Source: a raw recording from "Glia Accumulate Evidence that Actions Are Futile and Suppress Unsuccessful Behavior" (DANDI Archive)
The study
The authors image calcium in neurons, radial astrocytes (glia) or both across the brain of paralysed larval zebrafish that swim fictively in virtual reality, to ask how the brain detects that actions are failing and switches between active and passive behaviour.

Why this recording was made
It is one of many whole-brain recordings from different fish. The larva is 6 days old; GCaMP6f reports calcium in radial astrocytes. Tail electrodes record swim commands while a forward-drifting grating prompts swimming. The whole clip is open loop: swims give no visual feedback. The grating drifts forward throughout, at 2x speed from 22.6 to 23.0 s. The electrodes registered 13 swim bouts between 16.6 and 27.7 s and none otherwise. Light-sheet view from above, forebrain left, hindbrain right. Left panel: fluorescence, fixed contrast. Right panel: dF/F against each pixel's 20th percentile in the clip, lightly smoothed, black 0 to white +30%. 150 frames, about 0.4 s apart, 0 to 61.85 s. Each frame averages 4 mid-depth planes of 30, pixels binned 5x5, so single cells and depth may be lost. Motion and bleaching are not corrected. The excerpt was placed around a randomly chosen stop in swimming and may be uneventful. Scale not recorded.

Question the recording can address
Does radial astrocyte calcium change during the clip, where and when, and how does any change relate in time to swimming?

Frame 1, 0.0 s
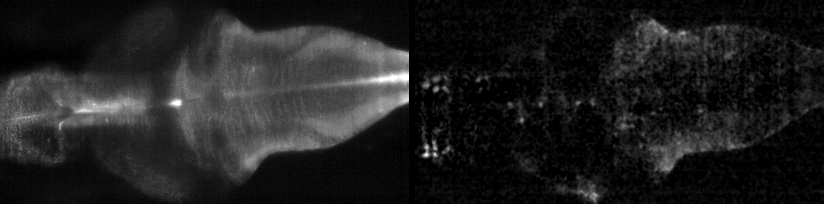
The radial astrocytes of this larva are near their low calcium level, and the fish is not swimming: the electrodes register no bout until 16.6 s. These glia normally keep their cell bodies near the midline ventricle and send long processes outward to the brain surface. That fits the bright midline and the fine crosswise striations of the hindbrain in the GCaMP6f image, although binning and plane averaging hide single cells.

In other larval zebrafish work, forward visual drift drives swimming, and swims that fail to produce the expected visual feedback recruit noradrenergic neurons. Noradrenaline raises astrocyte calcium through alpha1-adrenergic receptors, and the activated glia help suppress swimming, partly through hindbrain GABAergic neurons. Here the loop is open throughout, so every bout will be futile; the test is whether glial calcium rises during the bouts and how that rise relates to their end.

At present dF/F is close to zero through the central hindbrain, with only weak, diffuse elevation along its lateral margins and near the cerebellum. This could be the tail of an earlier glial response, but uncorrected bleaching could also make early frames look slightly raised. The scattered forebrain spots are probably slight movement or local fluctuation rather than a coordinated glial event.

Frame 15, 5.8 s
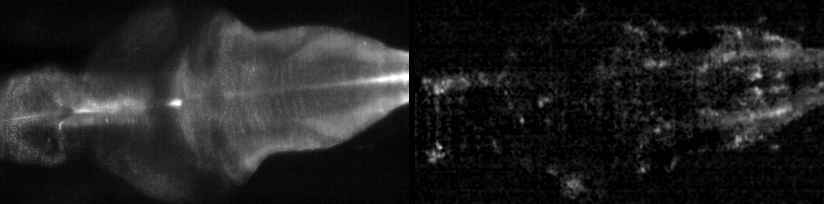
The radial astrocytes stay near rest for most of this interval: the weak lateral and cerebellar elevation fades over the first 2 to 4 s, and hindbrain dF/F is then nearly flat until 5.0 s. That fading would suit either the tail of an earlier glial response or early bleaching, and does not separate them.

By 5.8 s the caudal hindbrain changes abruptly. Roughly mirror-image lengthwise bands gain 10 to 12% and paired patches beside the midline 13 to 15%, while the lateral margins farther rostrally slip just below their earlier level. No swim bout is registered, so this cannot be a response to futile swimming. A brief local calcium rise, in glia or nearby neuropil, is possible; so is a shift of tissue in depth, since paired gains and losses follow anatomical borders. There is no measurable sideways movement. A decay over a second or more would favour calcium; an immediate, complete reversal would favour displacement.

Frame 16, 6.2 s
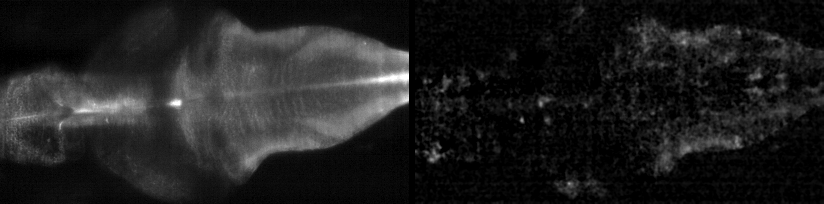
The caudal hindbrain's signal is already falling in this frame, but not all at one rate. The lengthwise bands drop from 10 to 12% to 4 to 5%, while the paired patches beside the midline keep about half of their 13 to 15% gain. Decay this fast is short for a global glial response, which lasts many seconds in larval zebrafish, but a brief calcium transient read out with GCaMP6f could look like this.

The lateral margins, which had dipped, now rise to about 7%, above where they stood before the event. Tissue returning to its old depth should restore the earlier level rather than overshoot it, so simple slipping and settling does not fully explain the sequence; a brief local calcium event with displacement superimposed remains possible. With no swim bout registered, there is no sign here of the broad, lasting response expected from futile swimming.

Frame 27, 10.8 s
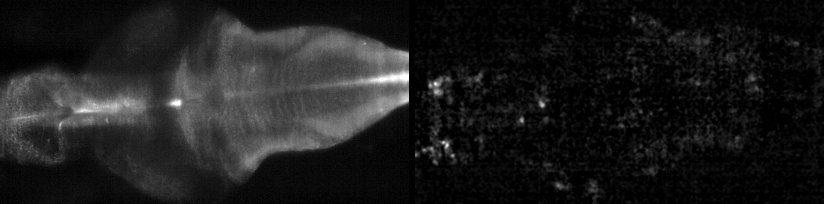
The hindbrain's radial astrocytes settle back to low calcium, and no coordinated glial response develops. The lateral margins peak at 6.6 s, fade by 7.5 s and then flicker within a few percent, together on both sides. The paired patches beside the caudal midline decline over about 1.5 s after the 5.8 s event, and one stays 3 to 4% above rest. Such a graded decay suits a brief local calcium rise better than a momentary displacement, though a small lasting shift could also leave a residue. With no bouts registered despite the forward drift, futility signalling has presumably not been engaged.

Small forebrain patches strengthen on one side by 7.9 s and on the other by about 9 to 10 s. Lasting for seconds makes local astrocyte calcium plausible, although slow drift across the speckled forebrain could look similar. The lateral midbrain patch brightens about every 4 s, at about 1, 5 and 9 s. Such regularity suits a rhythm imposed from outside, perhaps the passing grating, better than spontaneous glial calcium.

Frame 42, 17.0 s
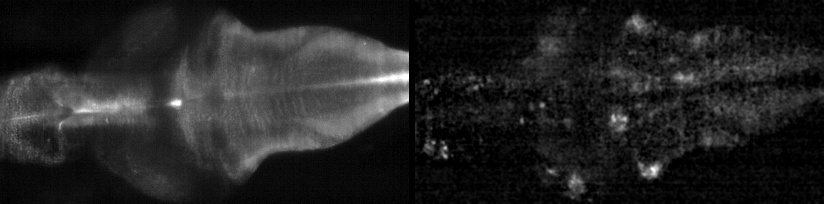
The radial astrocytes begin a broad calcium rise as the fish starts to swim. Hindbrain dF/F is at rest through 16.2 s; the first bout is registered at 16.6 s, and in that frame the lateral margins already gain. By 17.0 s roughly half the hindbrain and over half the midbrain exceed 3%, with modest bands flanking the caudal midline. Both rostrolateral corners and a patch beside the rostral midline are stronger, at 8 to 9%.

Beforehand, only small changes occurred: both lateral margins flickered together by a few percent between about 11 and 15 s, and forebrain patches came and went.

The timing suggests a swim-linked response. In other larval work, open-loop swimming raises astroglial calcium rapidly throughout the hindbrain [PMC12265949]. One bout is early for accumulated futility, so this first step could instead reflect motor or arousal input, and nearby neurons could contribute. Most of both regions gain with almost no loss and no sideways movement, which makes displacement a poor explanation for the whole pattern. Growth during further bouts would favour accumulating drive.

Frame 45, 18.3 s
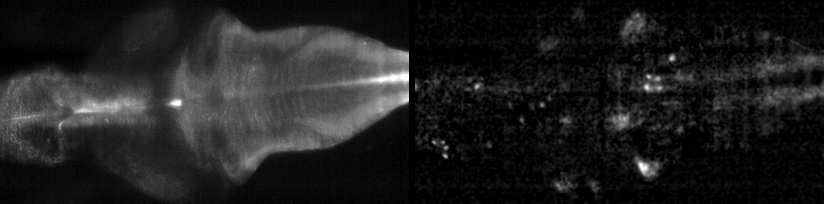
The radial astrocytes keep part of their first response while faster signals fluctuate on top of it. The two rows of foci beside the rostral midline climb from 6 to 8%, the compact spot farther lateral climbs from 9 to 15%, and the rostral patch and both rostrolateral corners hold at about 8 to 10%. Persistence at fixed sites suits calcium, in astrocyte cell bodies or microdomains as far as this binning can tell.

The broad caudal bands behave differently. They halve at 17.4 s and return, narrower and stronger, at 18.3 s, just as the lateral margins fall to baseline. In two other larvae recorded the same way, the same caudal bands jump during swimming, decay over about 1 to 2 s and oppose the lateral margins. This recurring anatomy suggests activity locked to bouts, in glia or in neuropil they cannot be separated from here, although swim-linked movement in depth is not excluded.

Averaged over the hindbrain the signal is only 2 to 3%, so no large global rise has developed yet.

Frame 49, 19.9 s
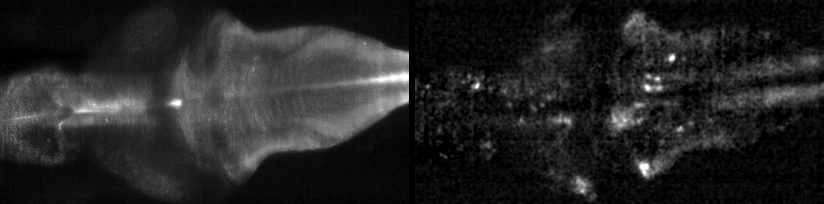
The radial astrocytes now enter a slow, sustained calcium rise as bouts continue. The paired bands beside the caudal midline reach 8%, up from 5% at 18.7 s, and extend farther rostrally. The lateral hindbrain margins gain at 18.7 s and stay raised, though unevenly, and both rostrolateral corners reach 12 to 14%. Over half the hindbrain and about two thirds of the midbrain now exceed 3%. Zones of different anatomy rising together for over a second fit slipping tissue poorly.

Local sites intensify too: the patch beside the rostral midline reaches 14%, the compact spot farther lateral climbs steadily to 24%, and the two rows of foci hold position at about 10%. The forebrain hardly changes, so the rise is not a general brightening of the image. A one-sided lateral midbrain patch brightens on its regular cycle of about 4 s.

Noradrenergic drive building over futile bouts would probably produce such a gradual rise, but noradrenaline is not measured here.

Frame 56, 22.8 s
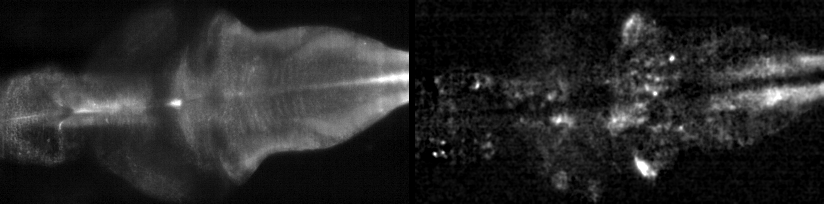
The radial astrocytes keep loading calcium as bouts continue, now across most of the hindbrain and midbrain. The mean hindbrain signal climbs steadily from about 4 to 6.6%, and roughly 70% of hindbrain and midbrain tissue exceeds 3%. The paired bands beside the caudal midline lead, doubling from 7 to 16%. A climb over seconds suits slow glial calcium, as accumulating noradrenergic drive would produce, although nearby neuropil or cell bodies cannot be separated at this binning.

The lateral margins swing on top of this. They weaken at 20.8 s, recover to 10% by 22.4 s and fall to 3% at 22.8 s, just as the medial bands jump. These opposing steps could be activity locked to single bouts or movement in depth with each attempt, and individual bout times are not given. The grating doubles its speed only at 22.6 s, so it cannot explain the earlier climb; one frame cannot show whether it contributes to the jump.

The rostral midline patch and foci stay raised at fixed sites. The forebrain remains largely uninvolved.

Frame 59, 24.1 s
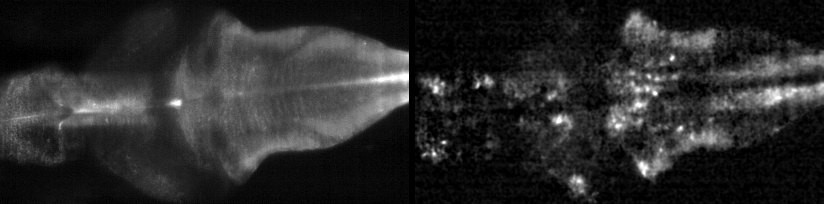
The radial astrocytes' hindbrain-wide calcium rise continues, while its balance shifts within a frame from medial to lateral. The paired bands beside the caudal midline hold near 18% at 23.2 to 23.7 s and dim to 15% at 24.1 s, as the lateral margins jump from 2 to 12%. The mean hindbrain signal still edges upward, to 7.6%, because the fast gain and loss largely cancel. The slow rise and the quick exchange are therefore probably separate processes: calcium accumulating in the glia, and something tied to individual swim attempts, either bout-locked activity or movement in depth.

The local sites share the slow rise. The foci beside the rostral midline reach 13%, more of them become visible from 23.7 s, and both rostrolateral corners reach 16%.

The lateral midbrain patch peaks strongly at 23.2 to 23.7 s. That follows the brief grating speed-up, but also falls on the patch's regular 4 s cycle, so it is not evidence of a response to the speed-up. Forebrain patches start to brighten on both sides at 24.1 s.

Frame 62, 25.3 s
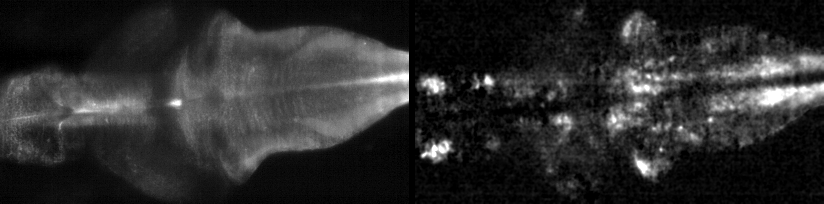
The forebrain's radial astrocytes probably join with a brief calcium event of their own, while the hindbrain rise continues. Paired patches in the rostral forebrain climb from 24.1 s to about 18 and 24% at 24.9 s and are still bright at 25.3 s. Mirror-image sites rising together within a second suggest a shared input, though sub-second depth movement of these dim speckles cannot be excluded. It occurs late in the swimming period, but a single coincidence does not tie it to the bouts.

In the hindbrain, the bands beside the caudal midline go from 18 to 12 and back to 20%, with the lateral margins doing the reverse. Calcium cleared by glia should not trade places every 0.4 s, so these swings are either faster bout-locked activity, perhaps in neuropil, or movement in depth. The slow component beneath is clear: the bands stay above 11% even at their dimmest, and about 85% of hindbrain tissue exceeds 3%. Accumulating noradrenergic drive would suit such a rise.

The rostrolateral corners stay bright and the lateral midbrain patch fades on its usual cycle.

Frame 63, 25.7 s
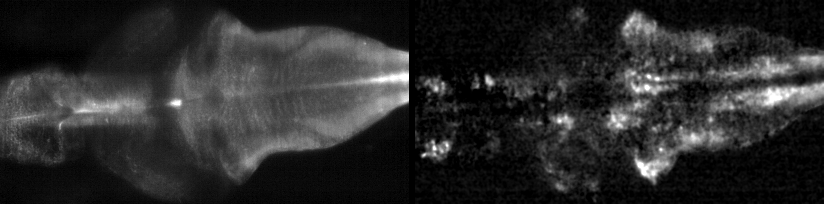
The radial astrocytes keep their hindbrain-wide elevation through another fast exchange between medial and lateral zones. The bands beside the caudal midline dim from 20 to 17% within one frame while the lateral margins rise from 5 to 12%, so the mean hindbrain signal barely changes, at about 8.5%. Compact landmarks stay in place, so tissue is not sliding sideways; movement in depth or activity locked to each bout could both produce the swing. In two other larvae the same zones oppose each other during swimming, which makes a reproducible swim-linked process more likely than accidental slippage.

The slow response is unaffected by these swings. The foci beside the rostral midline hold at 16% and both rostrolateral corners reach about 20%, as sustained glial calcium would.

The forebrain's paired patches fall to about half of their 24.9 s peak on both sides. A rise and fall completed in under 2 s is quick for a glial event, so brief glial calcium, nearby neuronal activity or slight displacement all remain possible.

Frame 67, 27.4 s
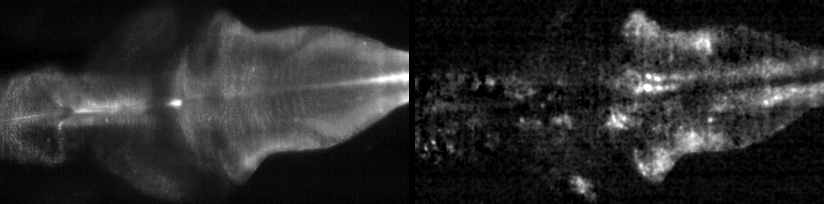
The radial astrocytes reach the height of their calcium rise near the end of the swimming period, with the last bout due by 27.7 s. At 26.6 s the mean hindbrain signal peaks at about 10%, more than 90% of hindbrain tissue and about 70% of midbrain tissue exceed 3%, and only the forebrain stays mostly low. The response is therefore broad and has grown for about 10 s of futile bouts, as noradrenergic activation of astroglia does in other larval work, though noradrenaline is not recorded here.

The fast exchange persists on top: the bands beside the caudal midline fall from 21 to 13% by 27.4 s, while the lateral margins gain from 10 to 16%. The foci beside the rostral midline follow neither zone and keep climbing, to almost 20%.

A one-sided lateral midbrain patch brightens at 27.4 s on its regular 4 s cycle, without a grating change, which again argues against a response to the earlier speed-up. The forebrain patches fade to rest.

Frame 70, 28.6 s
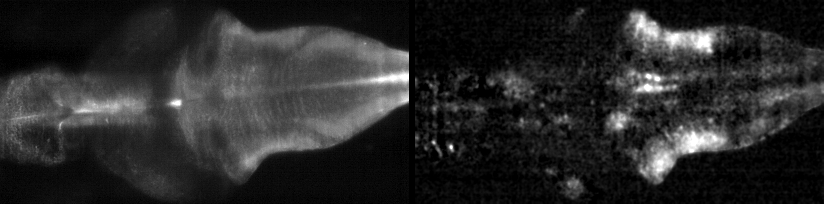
The radial astrocytes carry a high calcium level across the end of swimming, and the response now changes its distribution. The bands beside the caudal midline fall by more than half, from 17% at 27.8 s to 8% at 28.6 s, as soon as bouts end, so much of their signal was tied to ongoing swimming. Both lateral margins climb to 23%, the highest yet, and the rostrolateral corners also reach 23%. The foci beside the rostral midline peak at 27.8 s and start to decline.

A fast medial component that ends with the bouts and a slower lateral one that outlasts them would fit bout-locked activity ending over lingering astrocyte calcium. In two other larvae the lateral zones likewise stay high, or peak, after the last bout. Some of the sharp lateral step could still be tissue relaxing in depth.

The rise came before the stop and was greatest in the last seconds of swimming. That order allows glia to have helped end it, as noradrenergic astroglial activation can, but a single stop cannot show that they did.

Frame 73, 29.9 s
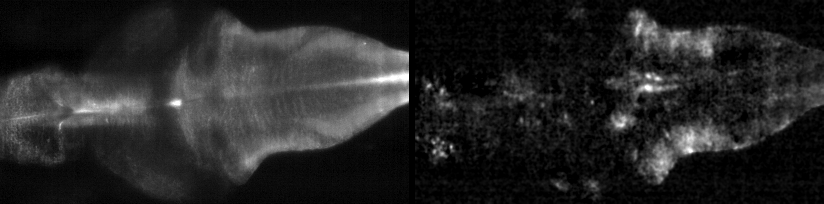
The radial astrocytes begin to recover, with signal falling across the hindbrain in the first 2 s after the last bout. The mean drops from 8 to under 6%, and about 70% of hindbrain tissue is still above 3%. The lateral margins fall from 23 to 15% by 29.5 s and then hold, the bands beside the caudal midline decline to 6%, and the midbrain falls faster, from over 4 to about 2.5%. The medial bands do not rebound as the margins dim, so the exchange between zones stops with swimming. That links the exchange to swim attempts, whether through bout-locked activity or movement.

The remaining signal suits astrocyte calcium being pumped out of the cytosol or back into stores, which outlasts the input that raised it. The beaded foci beside the rostral midline stay in place but fade by nearly 40% from their peak, from 21 to 13%.

The lateral midbrain patch dims on its cycle, while one-sided forebrain spots change without obvious coordination.

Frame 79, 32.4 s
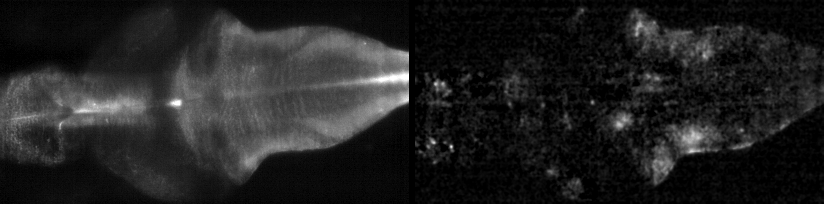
The radial astrocytes go on clearing calcium throughout the hindbrain. The two rows of foci flanking the rostral midline fall from 12% at 30.3 s to about 5% at 32.4 s, continuing a smooth decline that began as swimming ended and halved their signal in roughly 3 s. They neither move nor trade signal with their surroundings, so calcium being pumped out of the cytosol or back into stores is the likely process.

Other zones recover at their own rates. The lateral margins fall from 16 to 9%, the rostrolateral corners from 17 to 11%, the patch beside the rostral midline only from 11 to 9%, and the caudal midline bands, which dropped fastest, are under 4%. Such differences could reflect calcium handling in different cells or compartments, or lingering input. All of these sites rose during the bouts and are recovering after them, so the whole group, not the foci alone, is a candidate for swim-related glial activity; a single episode cannot establish the cause.

The lateral midbrain patch peaks again near 31 s, on its regular cycle.

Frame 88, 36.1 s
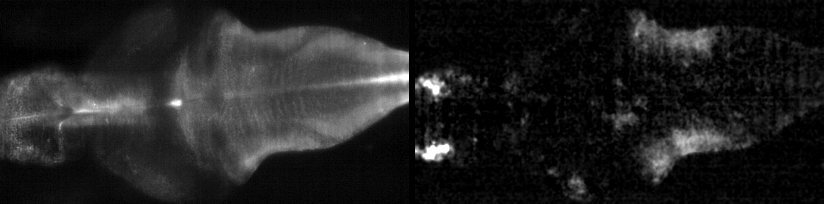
The forebrain's radial astrocytes probably now produce their strongest calcium event so far, about 7 s after the last bout. Paired patches start to rise at 34.5 s, first compact on one side and hazy on the other, and both exceed the +30% display ceiling by 35.7 s. They occupy largely the same sites as the briefer event near 25 s, which came during swimming, so the forebrain is active both with and without bouts. Fixed mirror-image sites, slow growth and no matching losses nearby fit calcium release better than tissue movement. The near-synchrony suggests a shared input, perhaps neuromodulatory, but nothing here identifies it. With no bouts or grating change now, immediate swim futility is not the trigger.

The hindbrain's recovery is interrupted laterally: both margins regain signal, from 9% at 32.8 s to 16% at 34.0 s, and remain near 13% while the medial bands fall to rest. This could be a second, smaller rise in lateral astrocyte processes or slow displacement. A small patch in the caudal hindbrain on one side also flashes at 33.2 s and decays over about 1.5 s.

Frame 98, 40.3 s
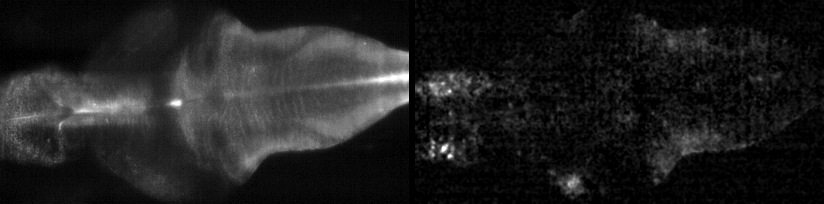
The forebrain's radial astrocytes pass their peak and probably clear calcium over the next 3 to 4 s. Both patches are strongest at 36.5 to 36.9 s, at about 28 and 41%, then break up into separate foci. Both sides rebound partly at 38.6 to 39.0 s, and by 40.3 s one side is weak haze while the other keeps several bright foci. Decay in place over seconds supports intracellular calcium rather than a brief shift, and the shared rebound again suggests a common input. The foci outlasting their surroundings suggest cells or microdomains that recover at different rates, although neither can be resolved here.

Both lateral hindbrain margins decline gradually, from about 13 to 6%, without medial gain. This is the slow tail of the response that built up during swimming, with the partial rise near 34 s on top, and clearance of glial calcium is its most likely explanation; slow settling could add to it.

The one-sided lateral midbrain patch disperses by 37 s and relights at 39 s, keeping its regular cycle, so it is probably driven from outside rather than by spontaneous glial activity.

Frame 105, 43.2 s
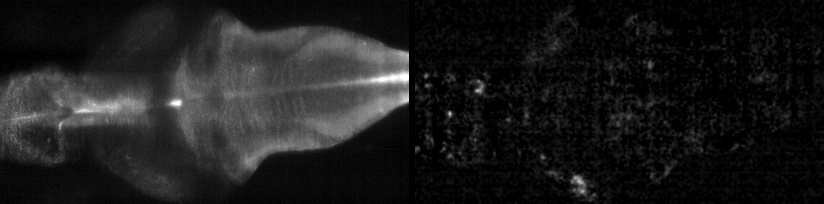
The hindbrain's radial astrocytes complete their recovery about 15 s after the last bout. Both lateral margins, the slowest zones, fall from 6% at 40.3 s to rest by about 43 s, when the whole hindbrain is back at its level before swimming. In other larvae, the open-loop astroglial rise likewise returns to baseline over tens of seconds [PMC12265949].

The forebrain finishes its own recovery at the same time, about 8 s after the paired event began. The diffuse signal on one side thins and the bright foci on the other shrink in place until only traces remain at 43.2 s. That slow, staggered decline fits calcium being pumped out of the cytosol or back into stores. A small spot near the midline keeps strengthening and a caudal cluster condenses from about 41.5 s, probably as separate local activity, although slight shifts of bright speckles could contribute.

The lateral midbrain patch breaks up by 41.1 s and re-forms by 43.2 s, again about 4 s after its previous peak.

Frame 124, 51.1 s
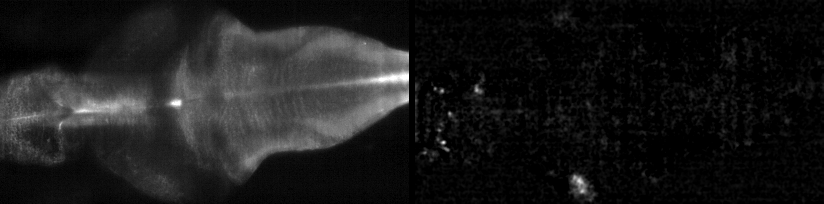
The hindbrain's radial astrocytes stay at rest in both medial and lateral zones. The rise that accompanied swimming is over, yet the fish, still shown the forward-drifting grating, does not resume swimming. Continued passivity therefore does not require hindbrain glial calcium to remain high; the fish was also inactive with low calcium before 16.6 s.

Activity is confined to the forebrain. Foci brighten on both sides by 45.7 s, much more strongly on one, then mostly shrink by 47.3 s to leave one or two bright spots. A weaker repeat of the 35 s calcium event is possible. However, thin lines trace the forebrain's rostral edge at 44.4 and 47.3 s, as slight tissue movement would produce, so displacement probably contributes. That also makes slow movement of bright speckles a fair alternative for the small near-midline spot, which holds throughout.

The lateral midbrain patch dims and returns at about 47 and 51 s, keeping its 4 s cycle. In two other larvae the lateral midbrain shows the same period, which points to the grating or the instrument rather than spontaneous astrocyte release.

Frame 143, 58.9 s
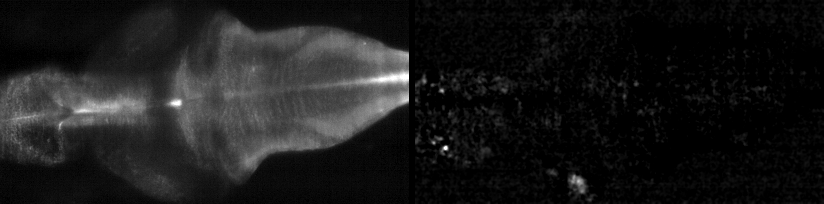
The forebrain's radial astrocytes probably produce another paired calcium event, about 19 s after the 36 to 37 s peak and 28 s after the last bout. Both sides are weak at 53.5 s, rise together from 54.4 s and peak at 55.6 s, at about 18 and 25%. They are largely back by 57 s, apart from a saturated core that shrinks to a single spot by 58.9 s on one side. The sites match the 36 to 37 s event closely and resemble the shorter one near 25 s, so the same forebrain cells or compartments are probably recruited repeatedly. Recurrence without bouts or a grating change suggests ongoing forebrain activity independent of immediate futility. The main fall takes about a second, quick for glia, so neuronal signal or movement in depth is not excluded; the lateral hindbrain dips by 3 to 5% as the patches rise.

Otherwise the hindbrain stays near rest, with faint lateral haze that comes and goes. The lateral midbrain patch keeps its regular 4 s cycle. The small near-midline forebrain spot fades.

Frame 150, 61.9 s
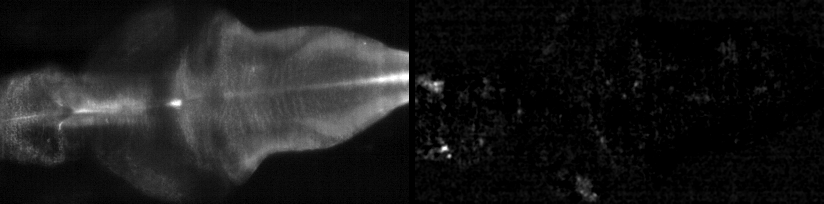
The forebrain's radial astrocytes show one more small paired rise as the clip ends, about 33 s after the last bout. On one side the saturated core is joined by a neighbouring spot by 59.8 s, and both hold. By 60.6 s that cluster swells and a patch appears at its counterpart across the midline. The patch drops at 61.0 s and recovers by 61.4 s, faster than glial clearance would suggest, so movement probably modulates it; its decay is not captured.

The lateral midbrain patch fades and returns on its 4 s cycle, and the hindbrain stays at rest, about 2% below its level before swimming, as mild bleaching would leave it.

Across the clip, the main glial event was the broad hindbrain and midbrain rise from 16.6 s, which grew through the futile bouts, peaked at about 10% in the hindbrain as they ended and decayed by 43 s. It preceded the stop, as glial suppression of swimming would require, but one uncontrolled stop cannot show that it caused it. The paired forebrain events ran on a separate schedule.

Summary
Radial astrocytes can raise calcium when noradrenergic neurons report futile swimming; in other larval zebrafish work, this rise helps suppress further swimming. Here every bout was futile, and a broad glial rise accompanied them.

Before swimming, the hindbrain stayed near rest apart from small flicker and a brief event at 5.8 s of unresolved origin. From the first bout at 16.6 s, signal rose across most of the hindbrain and midbrain and grew for about 10 s. At 26.6 s the hindbrain averaged about +10%, with more than 90% of its tissue and about 70% of the midbrain above +3%; the forebrain mostly stayed low. Fast opposite swings between the caudal medial bands and the lateral margins rode on this rise and stopped with swimming. The medial bands then fell by half within a second, the rostral foci halved in about 3 s, and the lateral margins, after a second rise near 34 s, reached rest by about 43 s.

Paired forebrain patches rose separately, near 25, 36 to 37 and 55 s, and weakly near 60 s.

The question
Yes: astrocyte-channel calcium signal changes clearly and in step with swimming. It starts with the first bout, builds through the 13 bouts, peaks in their last seconds (26.6 to 27.8 s) and decays over about 15 s after the last one. No sideways movement accompanies it, bleaching is only about 2%, and hindbrain rises with swimming occur in two other larvae recorded the same way. The rise precedes the stop, so it could have helped end swimming, but one stop without manipulation or individual bout times cannot show causation. The fish stayed passive to 61.9 s although hindbrain calcium had recovered, so lasting elevation is not needed for inactivity. Noradrenaline is not measured, and neuronal signal within the medial bands cannot be excluded.

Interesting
1. The response has two speeds. The caudal medial bands fluctuate within a bout or two and collapse when bouts end; the lateral margins outlast them by about 15 s. The same layout in two other larvae suggests bout-locked activity, perhaps in neuropil, beneath slow glial calcium, though depth movement could contribute to the fast part. Test with bout-aligned averages, a calcium-insensitive reference fluorophore and alpha1-receptor block, which should remove the slow part.

2. Paired forebrain sites are active repeatedly, once during swimming (25 s) and later without it. The largest event, at 36 to 37 s, decays over seconds and is probably calcium; the events at 25 and 55 s fall within about a second, so confidence there is lower. They could reflect a shared input independent of futility. Test with long, motion-corrected recordings at rest and neuromodulator receptor blockers.

3. A lateral midbrain patch brightens every 3.8 s throughout, and the lateral midbrain keeps the same period in two other larvae. It is probably imposed by the grating or the instrument rather than spontaneous glial calcium. Its peak just after the grating speed-up falls on this cycle. Test by stopping the grating or changing its speed.

